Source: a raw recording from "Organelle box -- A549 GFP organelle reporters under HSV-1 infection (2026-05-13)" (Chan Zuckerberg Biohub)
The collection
Live A549 human lung adenocarcinoma cells, each well carrying one GFP-tagged organelle marker, were filmed uninfected or with mCherry-tagged herpes simplex virus 1 (HSV-1) at MOI 3. For this marker there are 9 uninfected fields (well D4) and 16 infected fields (well C4). Fields of one well may overlap and are not independent replicates.

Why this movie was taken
It is one uninfected control field from well D4; nobody chose it for what it shows. Top left: GFP-tagged EEA1, a marker for early endosomes, as a maximum projection that may not span the cells' whole depth. Top right: label-free phase reconstructed from brightfield, one plane. Bottom left: the virus's mCherry channel, which would report infected cells, one plane; no virus was given here. Bottom right: Hoechst (DNA), one plane. Spinning-disk confocal, 0.352 µm per pixel. There are 8 frames, 3 h apart, at 0 to 21 h after virus was added to the infected wells. Cells can move, divide or detach unseen between frames. Fluorescence is shown at fixed contrast with gamma 0.7, and the brightest parts can saturate. No correction for bleaching, drift or focus was added.

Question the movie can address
Without virus, what do the EEA1 signal, the cells and their nuclei do over 21 h, as a comparison for the infected wells?

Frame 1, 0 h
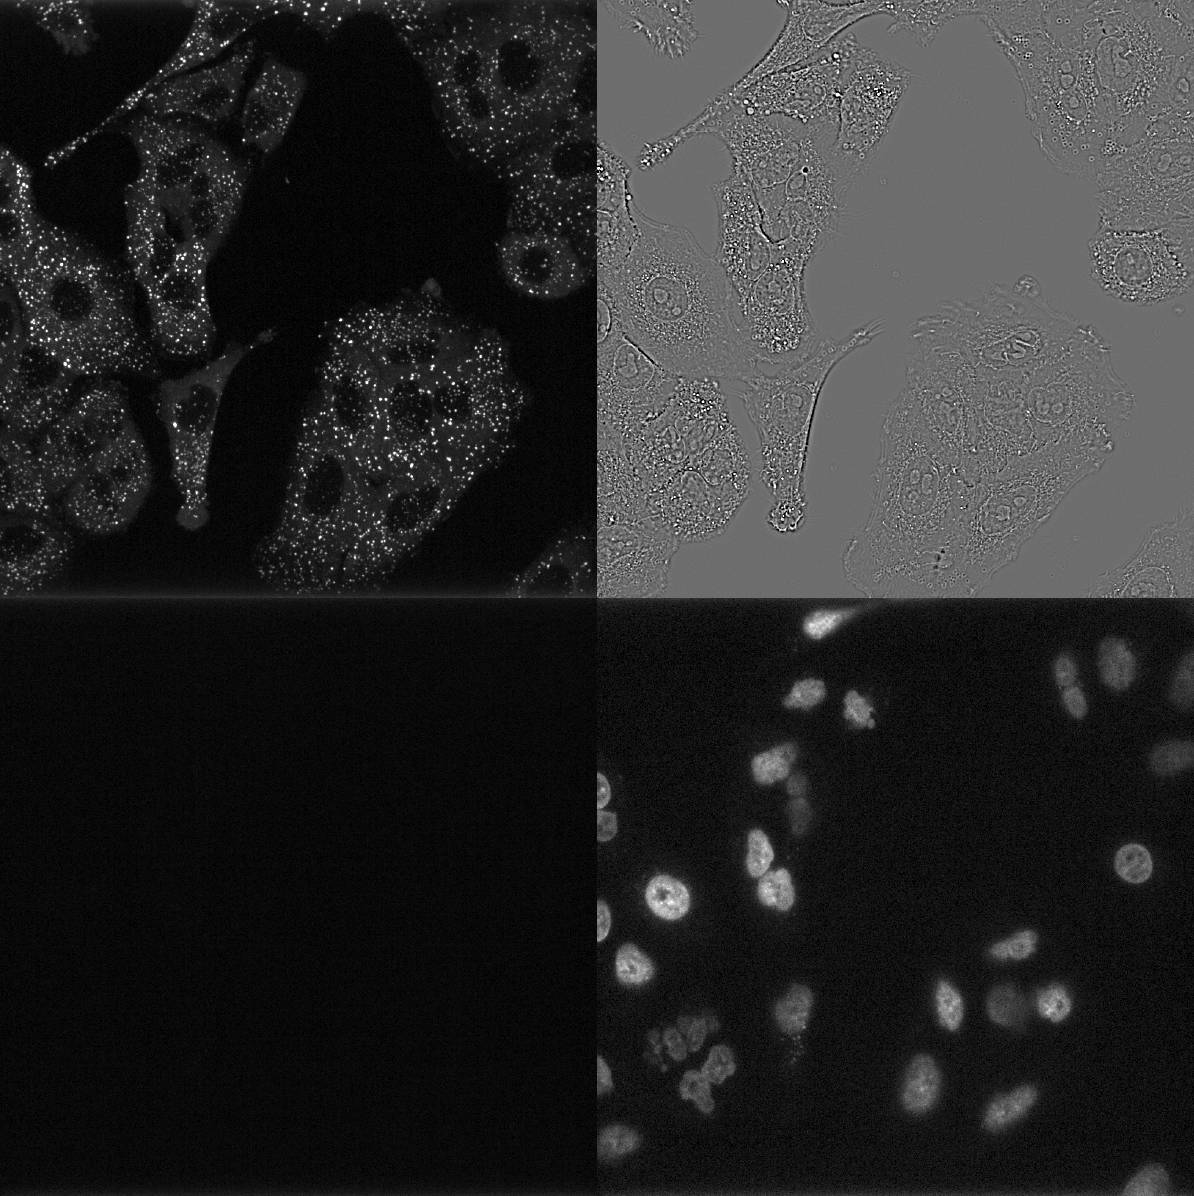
These A549 cells are running routine endocytosis. Vesicles internalised at the plasma membrane deliver cargo to early endosomes, where EEA1, a long coiled-coil tether, binds Rab5-GTP and the lipid PI3P and helps the membranes dock and fuse (PMC12162657); cargo is then recycled or sent on toward lysosomes. EEA1-GFP fits that picture here: discrete puncta, on average about 60 resolvable per cell, are scattered through the cytoplasm over a dim haze that is probably unbound cytosolic protein, while the nuclei stand out as dark gaps. The projection cannot show whether neighbouring puncta really touch.

HSV-1 can enter some cell types by endocytosis (PMC3192061) and remodels host membranes, so this uninfected field tests how far endosomes, cells and nuclei change on their own. The virus channel is dark, as expected.

The cells are attached and spread in epithelial islands separated by open substrate, which takes up about 40% of the field, with a few elongated cells, one drawn into a long process still dotted with endosomes. Many nuclei are ovals with visible nucleoli, but several are lobed or crumpled, and one cluster holds several small, irregular DNA bodies, probably from earlier faulty divisions. Abnormal nuclei therefore exist without virus. Differences in Hoechst brightness may partly reflect nuclei lying outside the single plane.

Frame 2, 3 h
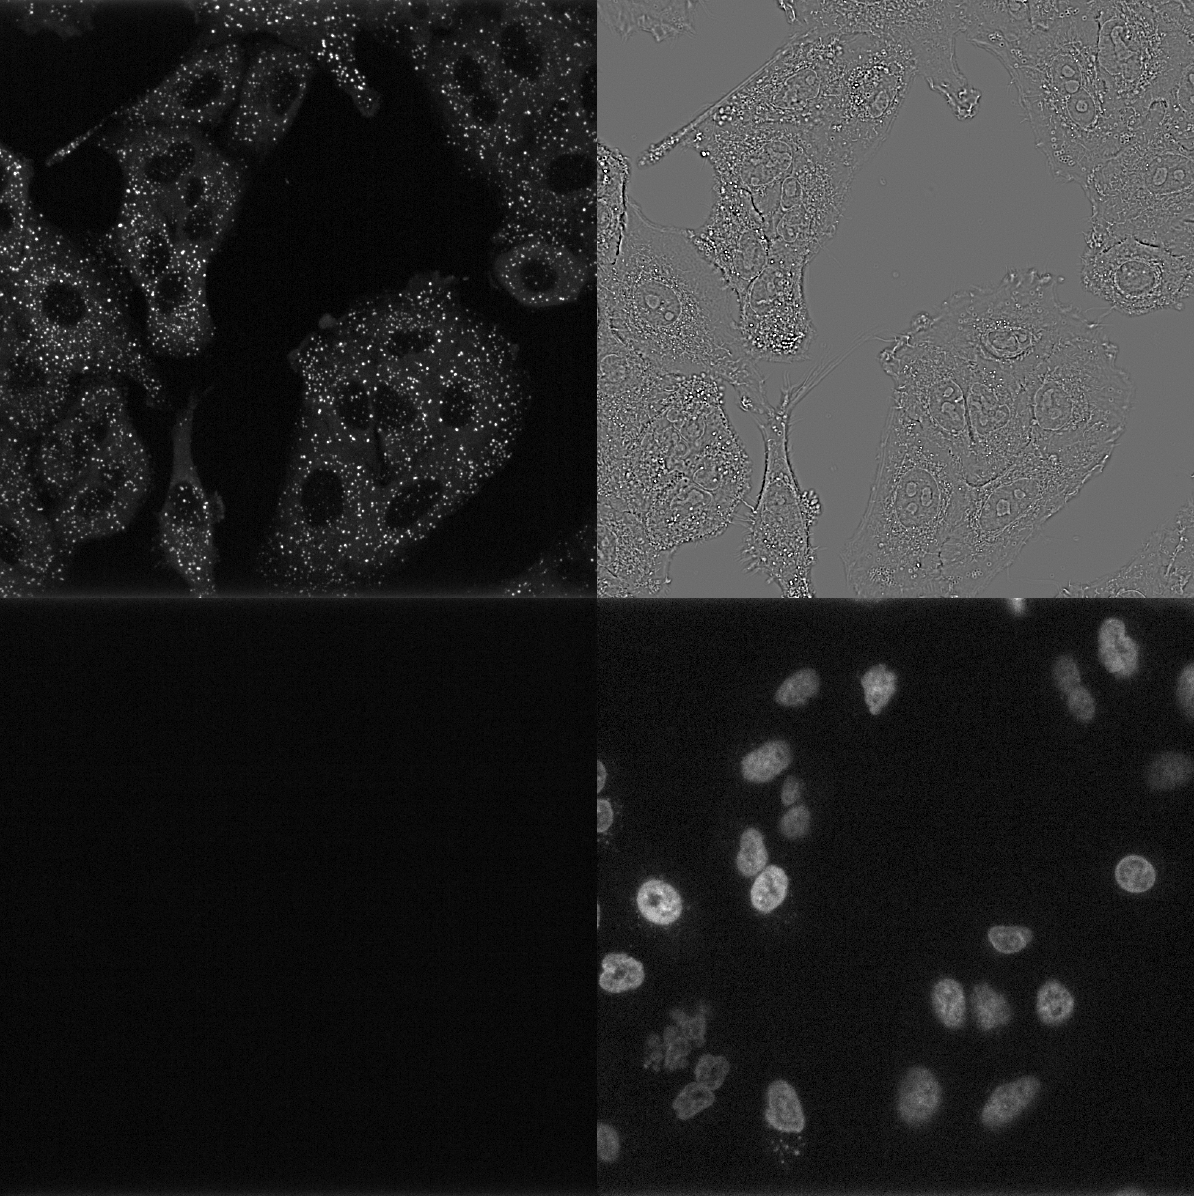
The epithelial islands largely hold their positions while the more solitary, elongated cells migrate. The spindle-shaped cell between the islands has carried its nucleus about 34 µm, roughly two nuclear lengths, leaving thin processes behind, probably retraction fibres where adhesions released late. The elongated cell at the top has moved its nucleus out of its earlier place, but its long process, still dotted with endosomes, stays anchored to the substrate. Another endosome-rich process now enters the gap from above, though three-hour gaps cannot prove it belongs to the same cell.

Several nuclei that were lobed or crumpled are now smoother and rounder, so part of that irregularity was reversible. Cell spreading or recovery from handling could relax the envelope; a changed focal plane may contribute. The cluster of small DNA bodies persists, fitting stable interphase micronuclei or lobes better than ongoing fragmentation. No mitosis is evident.

EEA1 puncta remain discrete and dispersed, with no clear sustained clustering and a nearly unchanged density, consistent with steady endosome turnover, though individual endosomes cannot be followed.

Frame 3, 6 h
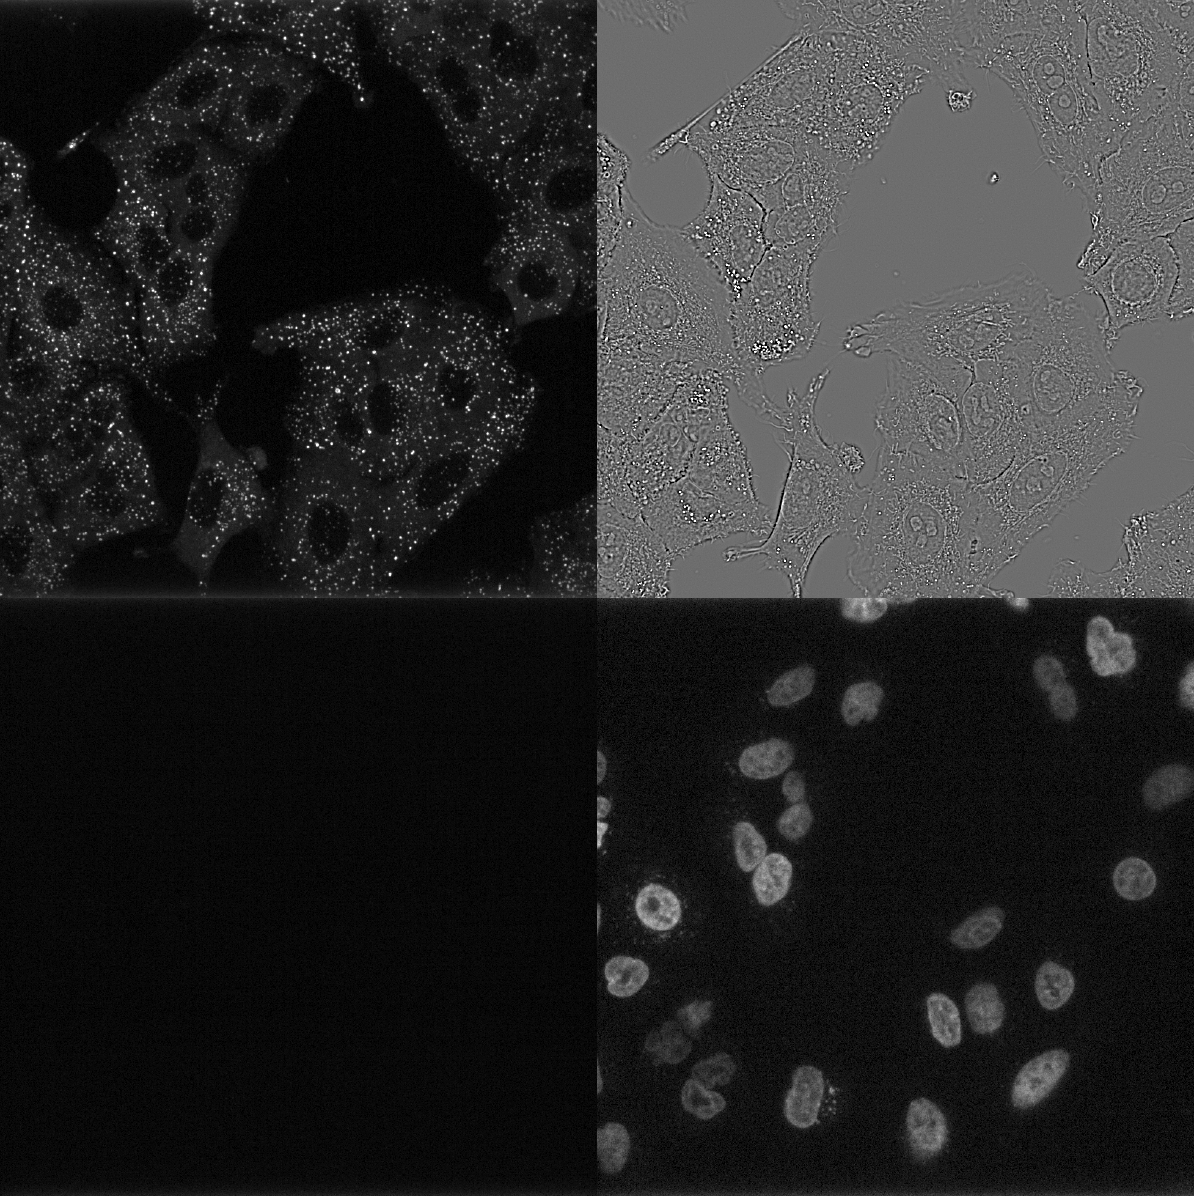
The cells are now pushing into the open space, led by edge cells that have polarised. In the lower island, the uppermost cell has replaced its ruffled border with a tapered protrusion aimed at the left island. Its nucleus has shifted about 12 µm the same way and tilted along it, as expected when actin-driven spreading and cytoskeletal pulling reposition the nucleus. EEA1 puncta occupy the protrusion, so endosomes spread into the new territory.

The spindle-shaped cell has widened into a several-pointed form and now reaches the island, while the process entering from above has thinned, probably retracting, with a rounded phase body at its tip.

The cluster of small DNA bodies now looks like fewer, smoother lobes, weakening my reading of stable micronuclei; a multilobed nucleus cut at another plane may explain it. Faint Hoechst specks lie outside several nuclei, perhaps dye in acidic vesicles or mitochondrial DNA; the spindle-shaped cell has carried such specks since 0 h.

Endosomes remain dispersed, and no mitosis is evident.

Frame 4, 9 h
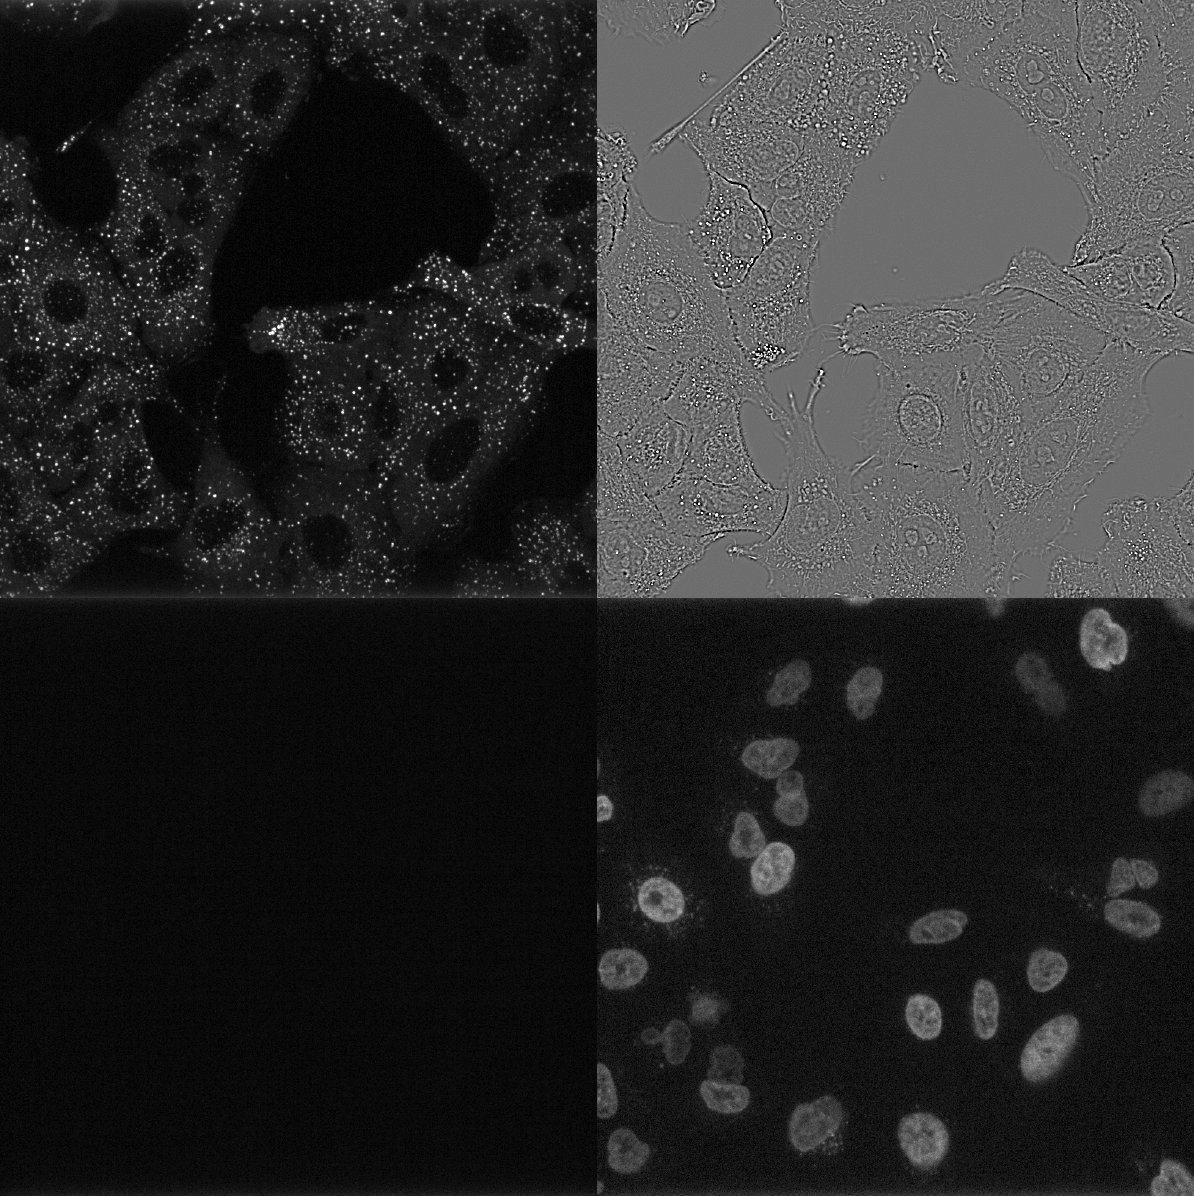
The two islands are joining as edge cells migrate into the space between them. On the right, an elongated cell has entered, probably from beyond the field's edge, and bridges the gap, its protrusion lying over or against the lower island and filled with EEA1 puncta. Beside it, where one round nucleus lay at 6 h, there are now two small, abutting nuclei with flattened facing sides and a boundary running between them. The cell has probably divided unseen and these are its daughters; a nucleus folded into two lobes by its new neighbour remains possible.

The uppermost cell of the lower island keeps the polarity it took up at 6 h: its nucleus has advanced about another 13 µm toward the same protruding tip. Endosomes now crowd in that tip, perhaps because membrane and adhesion receptors recycle heavily, or because a thicker tip projects more puncta. Such local crowding therefore occurs without virus.

Hoechst specks line the bridging protrusion, supporting a cytoplasmic organelle source. The spindle-shaped cell has spread against the island.

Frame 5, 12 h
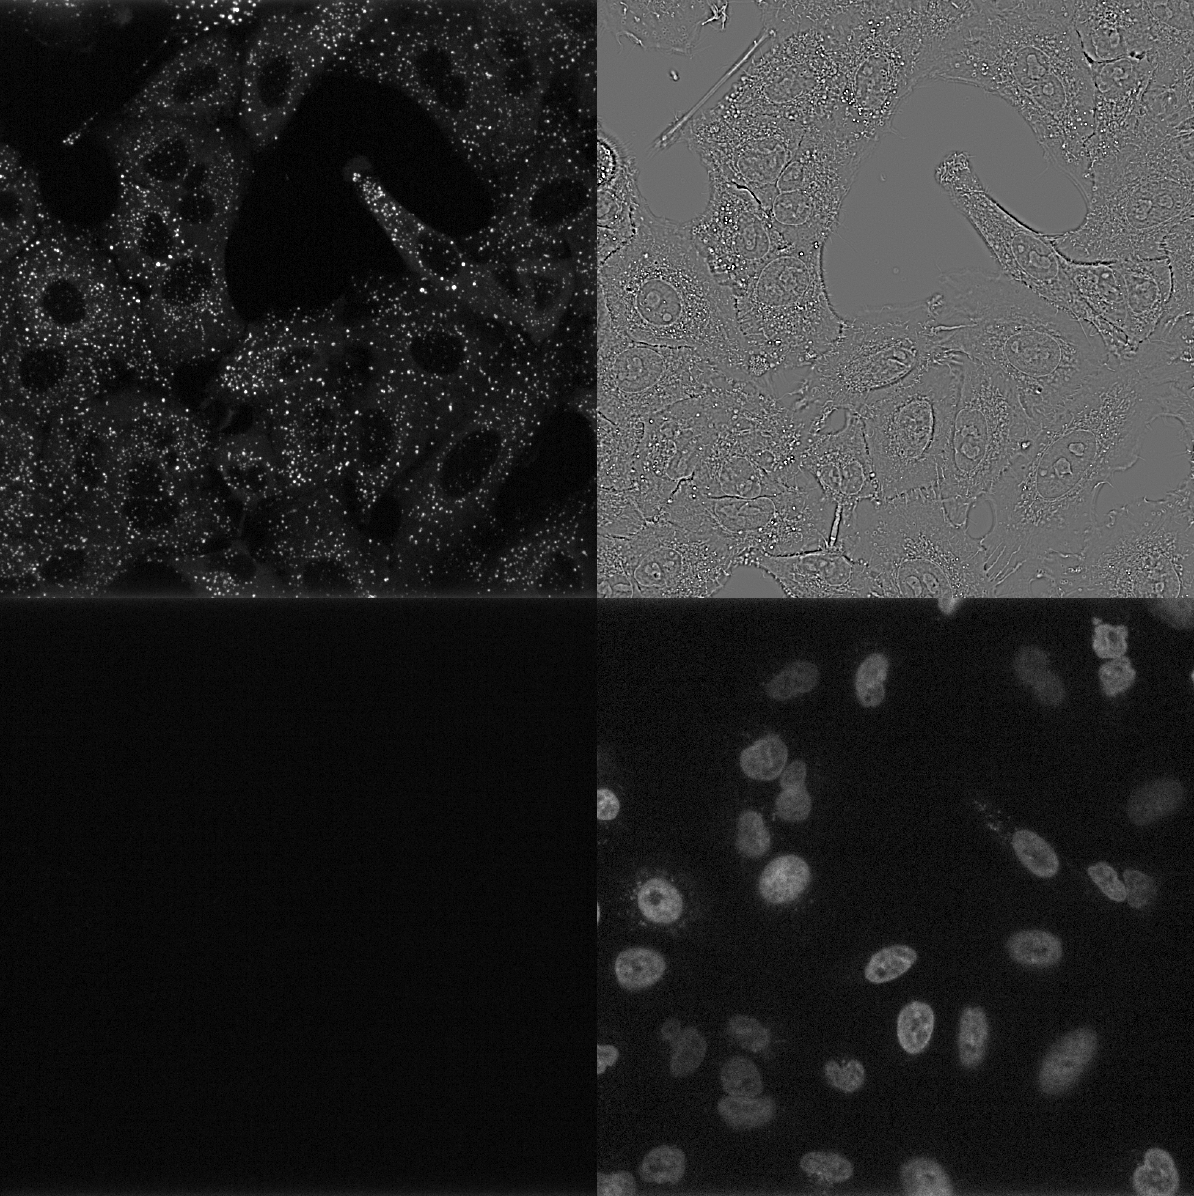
The cells are probably dividing as the islands merge. Near the upper right edge, two small, crumpled nuclei, each apparently in its own cell, replace one notched nucleus, as expected of daughters whose envelopes are still expanding. The spindle-shaped cell's place likewise holds two smaller nuclei, one notched, in cell bodies joined by a thin strand, perhaps a late intercellular bridge or a retraction fibre. At the left edge a cell has rounded up with a sharp rim and a fringe of retraction fibres, as cells do in mitosis, although its chromosomes lie outside the field. No mitotic figure was caught, so migration or separation of overlapping nuclei remains possible. Recent division could also explain crumpled nuclei that smoothed earlier.

The bridging cell has turned into the open space, advancing its nucleus about 40 µm, two nuclear lengths, behind an endosome-filled protrusion. The paired nuclei persist after it left, so its pressure was not what divided them.

The lower island's uppermost cell has moved its nucleus farther toward its endosome-rich tip, which now meets the left island, nearly closing the gap. EEA1 stays punctate throughout this remodelling, without infection.

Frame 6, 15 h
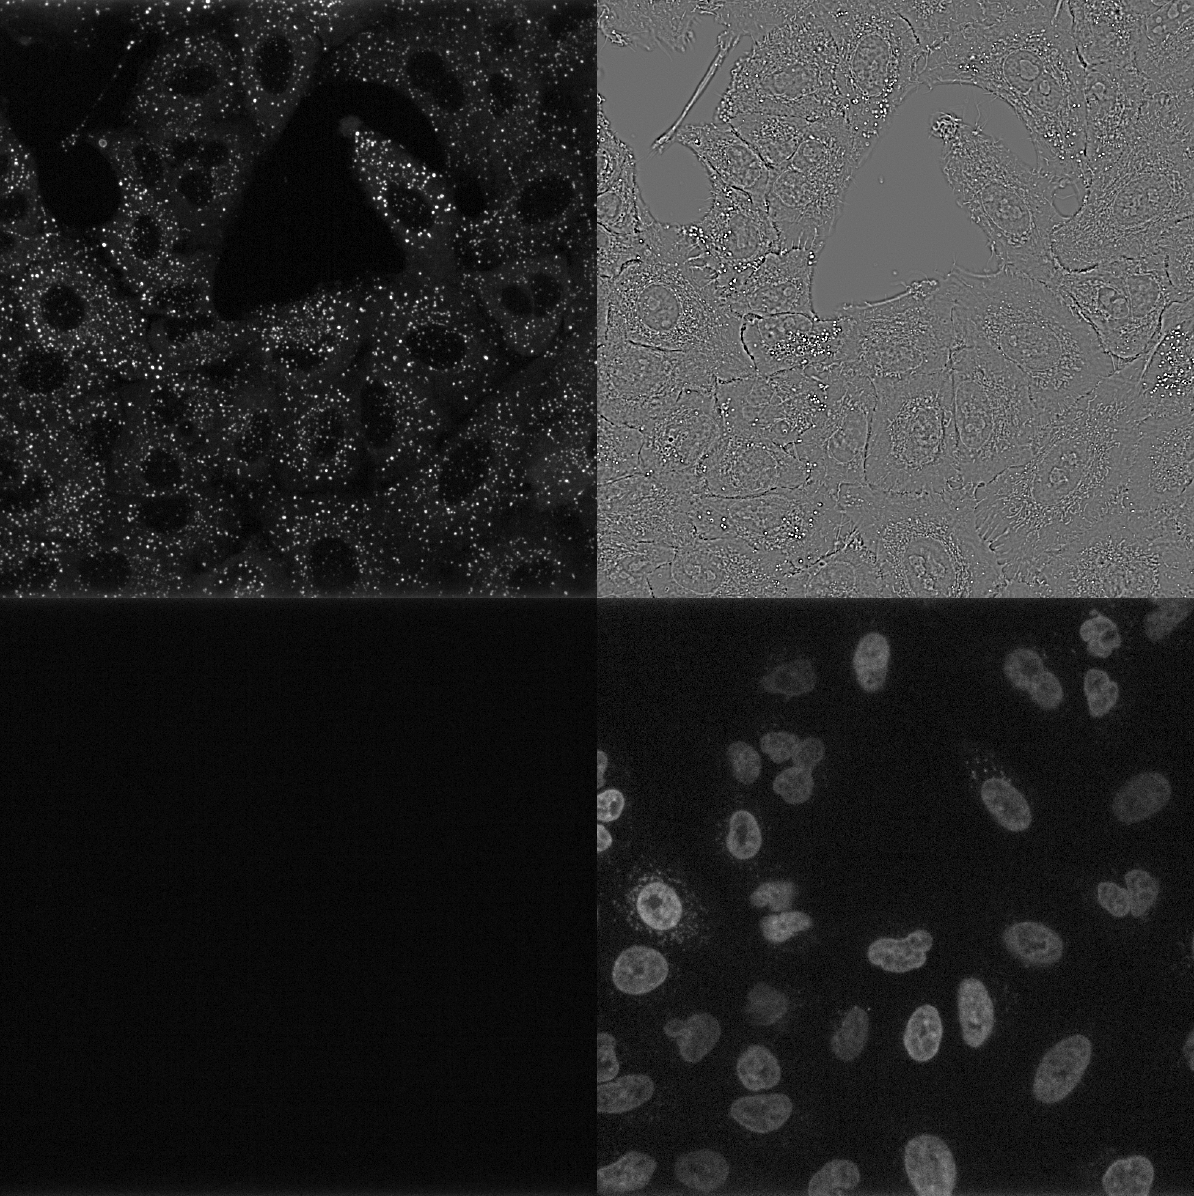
The epithelium is probably proliferating as it closes its gaps; cell cover rises from about 79% to 86% of the field, and the opening at the lower right has closed. In the left island, a large, bright nucleus has given way to two smaller ones in adjoining cell bodies, and a large round nucleus above it has likewise been replaced by two. Two such replacements within 3 h strengthen the case for division, although mitosis itself fell between frames. Both sites still contain EEA1 puncta, as expected if daughters share the endosomes. The crumpled pair near the upper right has moved apart but stays lobed, so not every envelope smooths within 3 h.

The uppermost cell of the lower island now abuts the left island, enclosing the open space. Its oval nucleus has become lobed and has backed away slightly from the contact, perhaps deformed by crowding or traction. The former bridging cell has moved farther into the gap and broadened. The paired nuclei beside its old place still abut, with a faint boundary between them; sister cells that have not yet moved apart fit best, but one binucleate cell is not excluded.

Hoechst specks increasingly surround one left-island nucleus, while EEA1 stays dispersed.

